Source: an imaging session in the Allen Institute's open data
# Somatostatin cells in mouse visual cortex: two pictures they barely answer, and a fourfold swing with arousal

A mouse that had been trained on eight photographs watched them flash for an hour with nothing to earn. In its primary visual cortex, most of the recorded somatostatin (Sst) inhibitory neurons acted as a group. Six of the pictures drove them, and the other two hardly did. On average they answered four times more strongly when the mouse ran than when it rested, and more strongly to the second flash of a picture than to the first. Which of them answered most depended on where the eye was pointing.

Their activity was far from a steady background. It was greatest with the right pattern on the retina and an alert animal. A few labelled cells near the surface followed different rules.

## The circuit and the experiment

Other work has established the outline of the circuit. Sst cells in the upper layers collect excitation from many surrounding pyramidal cells and return inhibition to their dendrites. They favour large stimuli and help a wide pattern suppress the response to its own centre (Adesnik et al., 2012). The excitatory synapses they receive strengthen during a burst of input, so sustained activity recruits them best. They also inhibit, and are inhibited by, a second class of interneuron, the VIP cells.

The mouse was a four-month-old male whose Sst cells carried the calcium indicator GCaMP6f. It had learned to lick for water when a repeating picture changed, and had met these pictures in ten earlier sessions. This was its first passive session, with the spout withdrawn. Pictures appeared for 250 ms every 750 ms. The picture changed 358 times, and 181 flashes were left out. Five minutes of grey screen came before and after, and ten repeats of a 30-second film ended the session.

Three planes, nominally 75, 150 and 225 µm deep, were imaged about 11 times a second and held 12, 8 and 6 usable cells. Twenty of these 26 were clearly driven by the flashes. Seventeen answered several pictures and are called broad cells here, while three narrow cells were each dominated by one picture. The broad cells began to brighten about 60 to 90 ms after picture onset and peaked at 250 to 300 ms.

A response below means the brightening that a flash added, allowing for leftover calcium, as a percentage of resting fluorescence. For the broad cells as a group, 1 stands for their usual response to the six pictures that drove them. Intervals are 95% confidence intervals. All measurements come from this one session, and the proposed mechanisms were not tested.

## 1. The broad cells share two blind spots

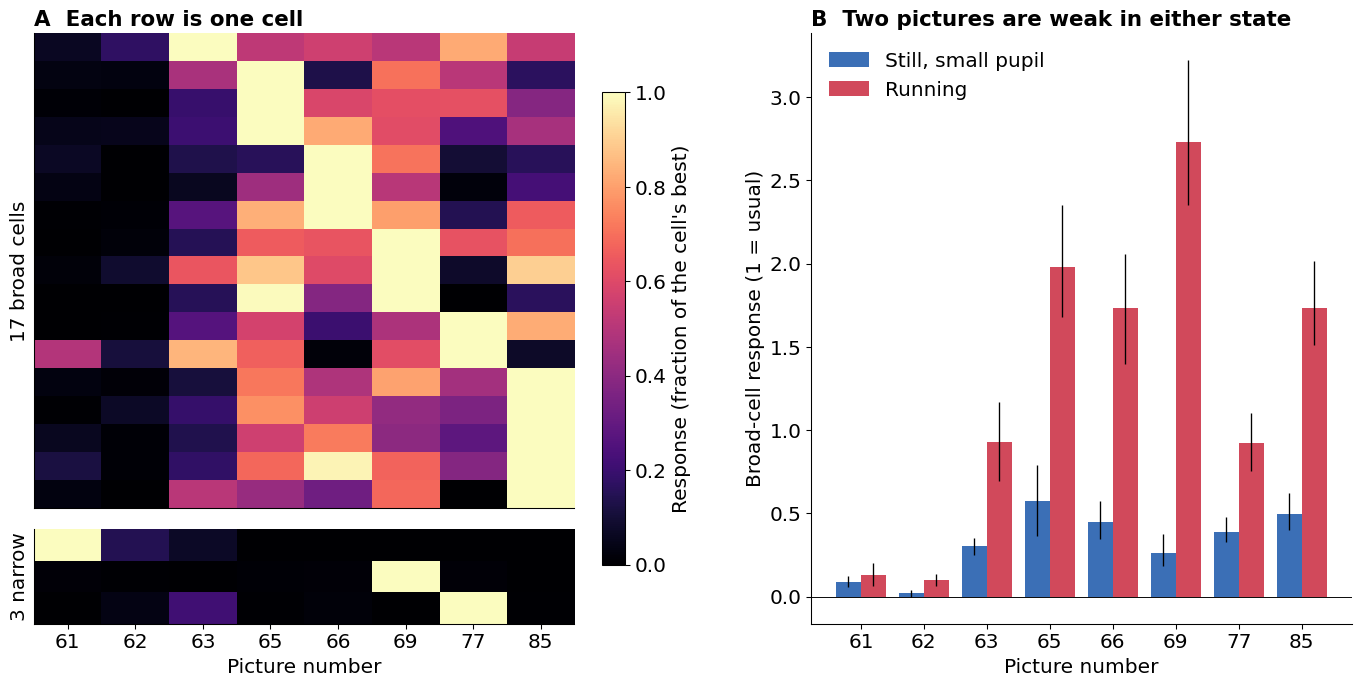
The typical broad cell brightened by 44% to its best picture, with a range of 13% to 182%, and its second-best picture was about four-fifths as effective. Favourites were spread over six pictures. The cells agreed much more about what they ignored. Pictures 61 and 62, as the Allen collection numbers them, evoked only 8% of the response to the other six. They were the two weakest pictures for 12 of the 17 cells, and only one broad cell answered either of them substantially.

This common gap accounts for most of the resemblance between the cells. Their preferences correlated at 0.49 on average across all eight pictures, but at only 0.16 across the six effective ones. The gap was present in both halves of the hour and during both rest and running. It also appeared in the neuropil, the mesh of labelled axons and dendrites between the cell bodies. At all three depths the neuropil gave the two pictures 20% to 31% of its usual response, so the gap extends beyond these particular cells. Yet one narrow cell preferred picture 61 above all others and brightened by 89%.

The likely cause of the gap is shared input. Neighbouring Sst cells pool from the same patch of cortex, which looks at one part of the screen. Sst cells are also known to prefer high contrast, whereas VIP cells and many superficial pyramidal cells respond at low contrast (Millman et al., 2020). A reasonable guess is that pictures 61 and 62 offer little contrast at this spot. The pictures were not available to check. If the guess is right, each scene lays its own patchy map of dendritic inhibition across the cortex.

## 2. Arousal raises the response about fourfold, but not evenly

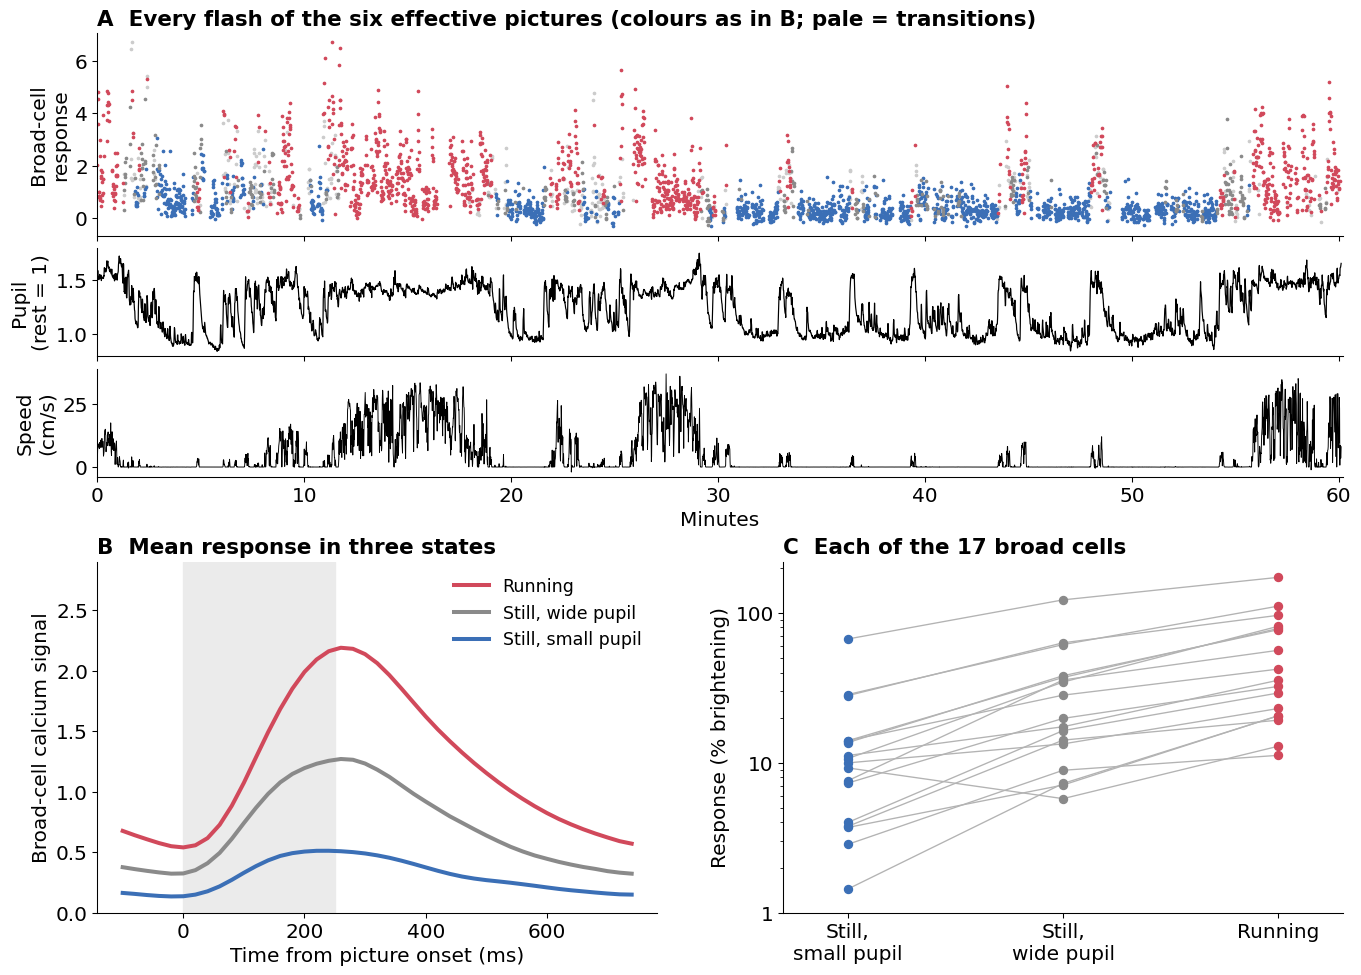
With no task to hold it, the mouse moved between two very different states. It ran during 36% of the flashes and sat still with a small pupil during 43%, including most of a 25-minute stretch in the second half.

The broad cells followed. Their group response was 0.41 at rest and 1.67 during running, a factor of 4.1 (interval 3.2 to 5.1). All 17 cells increased, at every depth. Chance alignments with behaviour never gave more than 1.7.

Running itself was not required. When the mouse was still but its pupil was wide, the response was already 2.2 times the resting one, although a wider pupil also lets in more light. Once the mouse moved, speed added nothing: the response was 1.64 at 1 to 5 cm/s and 1.55 above 25 cm/s. Nor did arousal do much without a picture. On the grey screen, running raised the same measure by 0.05, against 1.26 with an effective picture.

Arousal did more than turn up the volume. Running raised the response to five of the effective pictures 2.3 to 3.7 times, but the response to picture 69 about tenfold. That picture went from the weakest of the six at rest to the strongest during running (first figure, panel B), and its share of the response grew in all 17 cells. Similar gains held with the eye near its resting position.

The larger responses were easier to tell apart. The 17 cells identified which of the eight pictures was on the screen in 77% of held-out flashes during running and 58% at rest, where chance is 12.5%. The responses also took longer to build, reaching half height at 128 ms rather than 98 ms. Arousal may add a late component.

Fading of the preparation cannot explain the weak responses at rest, because running responses held at 1.77, 1.47 and 1.64 across the three thirds of the hour. Resting responses did fall, from 0.87 to about 0.3, so the factor was near two early and near five later. The resting pupil hardly changed, so this could be habituation that arousal overrides rather than deeper rest.

A well-known model holds that running excites VIP cells, which silence Sst cells. These cells went the other way, as Sst cells have in other studies with large visual stimuli (Pakan et al., 2016; Dipoppa et al., 2018). Probably arousal raises the visual responses of pyramidal cells, some more than others, and Sst cells, which need a good deal of pooled input before they fire, magnify the increase. Direct excitation by acetylcholine could contribute.

## 3. The second flash of a picture beats the first

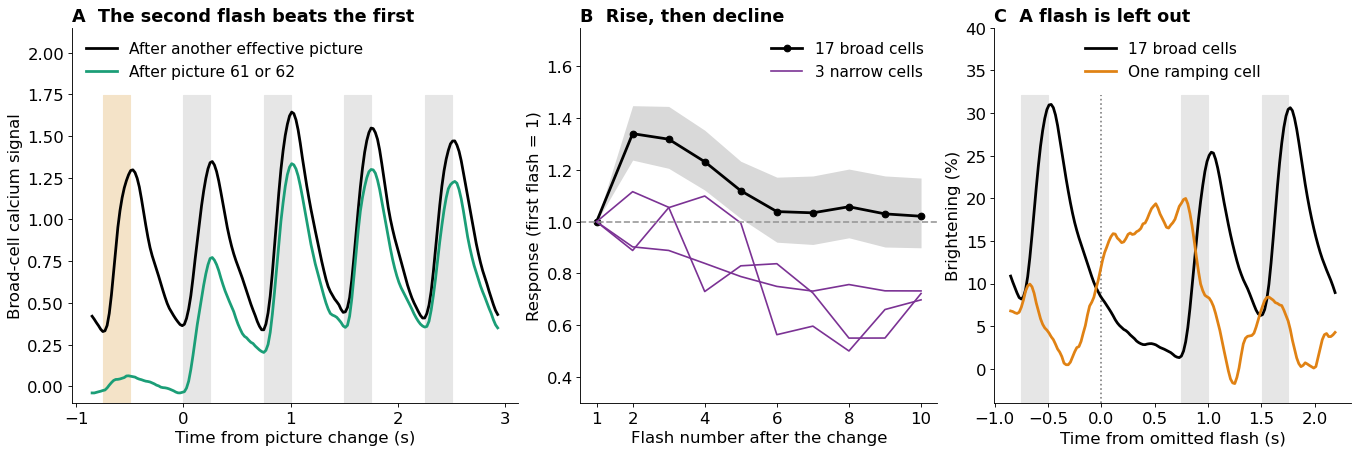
Most visual neurons respond best to a fresh stimulus and then adapt. The broad cells peaked one flash late. Across 256 changes to an effective picture, the second flash evoked 34% more than the first (interval 24% to 45%). Sixteen of the 17 cells leaned this way, and 11 did so convincingly on their own. The third flash was just as strong. By the sixth, about four seconds after the change, the response had sunk back to its starting level.

What came before mattered. After a run of picture 61 or 62, the first response was only 0.66, and the second was 61% larger, a figure that depends on the allowance for leftover calcium. After another effective picture, the last flash of the old picture (the tan band in panel A) gave 0.99, the first of the new one gave 1.00, and the second gave 1.27. Here the size of the group response marked the change 750 ms late.

A simple pile-up of calcium in the indicator does not explain the growth. Cells that liked the old and new pictures about equally began the first and second flashes with the same leftover fluorescence, yet their second response was 30% larger. Pupil size and running speed did not rise after changes, and the increase was still 30% when the eye stayed put. It did depend on state. It was 42% during running and an uncertain 11% at rest. The cells most amplified by arousal also tended to grow most on the second flash (rank correlation 0.62).

Strengthening synapses are the obvious candidate. A new picture recruits a partly new set of pyramidal cells, whose synapses onto Sst cells would start weak and be primed by the first flash. Adaptation of those pyramidal cells would then bring the later decline. One result sits awkwardly with this. Such priming is usually brief, yet an omitted flash, which stretched the gap to 1.25 seconds, left the next response at 97% of the previous one (interval 84% to 112%). Its peak in panel C is lower because it starts lower. Another possibility is that other interneurons briefly hold Sst cells back when the picture changes.

Either way, Sst inhibition would peak just after a new picture has been seen once, and could help damp its repeats. This need not hold everywhere. With continuous high-contrast stimulation, about two-thirds of Sst cells weaken over time and a third strengthen (Heintz et al., 2022).

## 4. A missing flash leaves the group quiet

When an expected flash failed to appear, none of the 20 picture-driven cells rose to mark it. The broad cells simply decayed towards rest, as panel C above shows, and gave no sign of anticipating the rhythm.

One faint cell at 150 µm did the opposite. Five of the pictures pushed it down, and it climbed during the grey gaps. When a flash was omitted it stayed high until the next one arrived, averaging 18% above baseline against 4% after an ordinary flash. Its climb began before the omitted flash was due, so release from suppression is enough to explain it without any signal of surprise.

VIP cells ramp in this way with familiar pictures (Garrett et al., 2020). The broad cells are unlikely to be this cell's main source of suppression. Picture 62, which they ignored, pushed it down strongly, while pictures 66 and 85, which drove them well, did so far less. The cell is weak evidence for a separate type. It lay at the edge of the field, and its omission activity was clear only in the first half of the hour.

## 5. Eye position shapes which cells answer

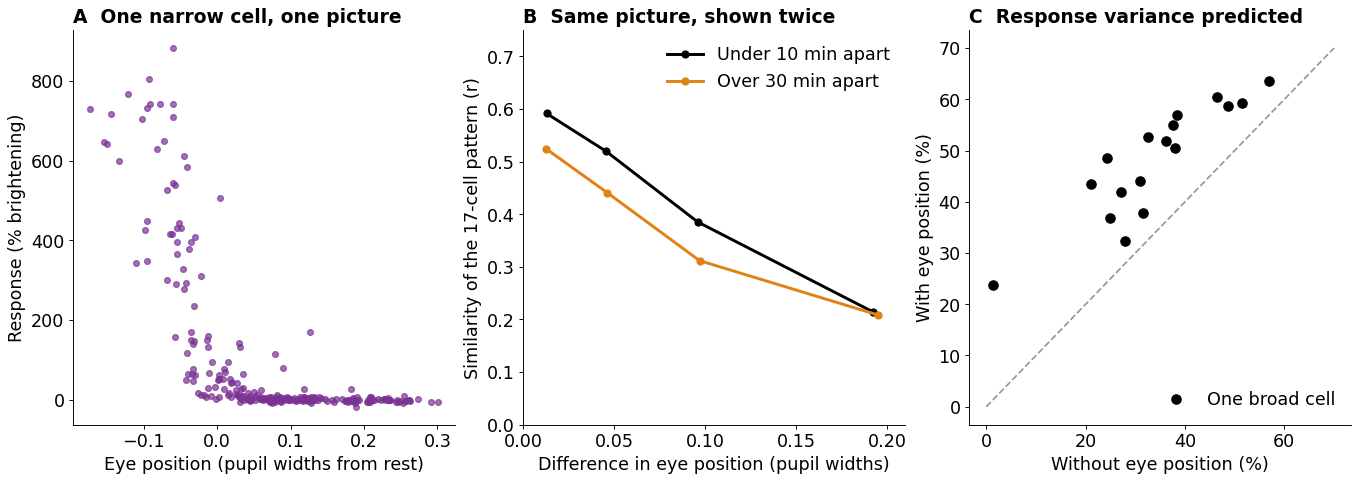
The aroused mouse also moved its eyes. It shifted gaze about 14 times a minute while running and less than once a minute at rest. The horizontal positions spanned about a third of the width of the dilated pupil.

These shifts explained about a quarter of what would otherwise look like noise. With the pupil wide, picture identity, running, pupil size, elapsed time and flash number together predicted 33% of the typical broad cell's response variance in held-out minutes. Adding horizontal eye position, with a separate effect for each picture, raised that to about 50%. All 17 cells gained more than chance allowed. Sideways movement of the brain under the microscope added only one percentage point.

The extreme case was a narrow cell that answered picture 69. With the eye just to one side of its resting position, it brightened by 443% on average. With the eye to the other side, the same picture gave 4%, although the pupil was equally wide. Not every cell was so particular: the narrow cell for picture 77 gave 343% and 281% at those two positions.

The simplest explanation is that an eye movement slides the picture across the retina, bringing different edges and textures into each cell's receptive field. No signal about eye position itself is needed, though one is not excluded. These Sst cells, for all their pooling, appear sensitive to the local layout of a scene, and each in its own way.

## 6. Preferences shift more with gaze than with time

The broad cells kept the general shape of their preferences, with a median correlation of 0.81 between the two halves of the hour. That is lower than the 0.95 found between randomly interleaved halves, and 8 of the 17 kept the same favourite picture, against about 12 for random halves. Taken alone, this could pass for a drifting code.

Behaviour explains at least part of it. The mouse ran for 52% of the first half and 19% of the second, and preferences during running and rest correlated at only 0.72. It also looked in different directions when it ran. Among aroused flashes, two showings of the same picture at the same eye position gave patterns across the 17 cells that correlated at 0.59 when under ten minutes apart. They still correlated at 0.52 when over half an hour apart. With the eye in clearly different positions, the correlation was 0.21 at either delay (panel B above).

A glance thus changed the pattern about five times more than half an hour did. The inputs to these cells were probably close to stable. The small remaining change could come from a slow shift of focus, since the cells' resting brightness ended the session at anywhere from 0.4 to 1.5 times its starting value.

## 7. A minority are specialists, and few cells are truly silent

The three narrow cells all lay in the shallowest plane. They preferred pictures 61, 69 and 77, and their second-best pictures evoked only 1% to 21% of the best response. They kept their favourites all hour. The one for picture 77 answered 559 of its 560 flashes.

They differed from the broad cells in more than tuning. Running raised their responses only 1.2 to 1.8 times. They showed no reliable growth on the second flash, and by the eighth to tenth they had fallen to 61% to 74% of their first response, reliably so in two. Yet during its own picture, the picture-77 cell fluctuated with the broad cells from flash to flash (correlation 0.32, against 0.24 among them). The picture-69 cell hardly did (0.08 against 0.47).

The film exposed more specialists among the six cells that the pictures barely drove or mostly suppressed. One cell, which no picture raised by more than 6%, brightened by about 270% around 18 seconds into the film, and answered strongly on nine of the ten repeats. Another, which dipped during most pictures, brightened by nearly 1,000% early in the film. It was the most repeatable cell of all, with a correlation of 0.75 between repeats against 0.32 for the typical broad cell. Conversely, the dependable picture-77 cell found almost nothing in the film.

Only three of the 26 cells gave no more than marginal average responses to anything shown. All three produced occasional transients of over 200%, so they were alive, and their preferred stimuli may simply have been missing.

Sharp tuning and steady adaptation are more typical of pyramidal cells than of Sst cells. Two of the narrow cells and the strongest film cell were also unusually bright and lay close together. They could be a distinct Sst subtype that samples few inputs, or cells of another class labelled by mistake. This mouse line does label some non-Sst cells, although those documented in cortex are fast-spiking interneurons and are rare in the upper layers of visual cortex (Hu et al., 2013). The recording cannot settle their identity.

## What this session adds up to

The main results do not hinge on setting the unusual cells apart. With all 26 pooled, the two weak pictures gave 18% of the response to the others, running multiplied responses by 3.5, and the second flash exceeded the first by 28%. The effects also survived different allowances for stray light from the neuropil.

During the flashes, then, these Sst cells were most active when an alert animal saw an effective picture for the second or third time in a row. A plausible reading is that they supply inhibition in step with the recent, pooled activity of the cortex around them, so that the brake tightens when excitation is strongest. Pyramidal cells were not recorded and calcium is not a linear count of spikes, so the size of that inhibition remains unknown. One passive session also cannot say how much of this pattern is owed to training.

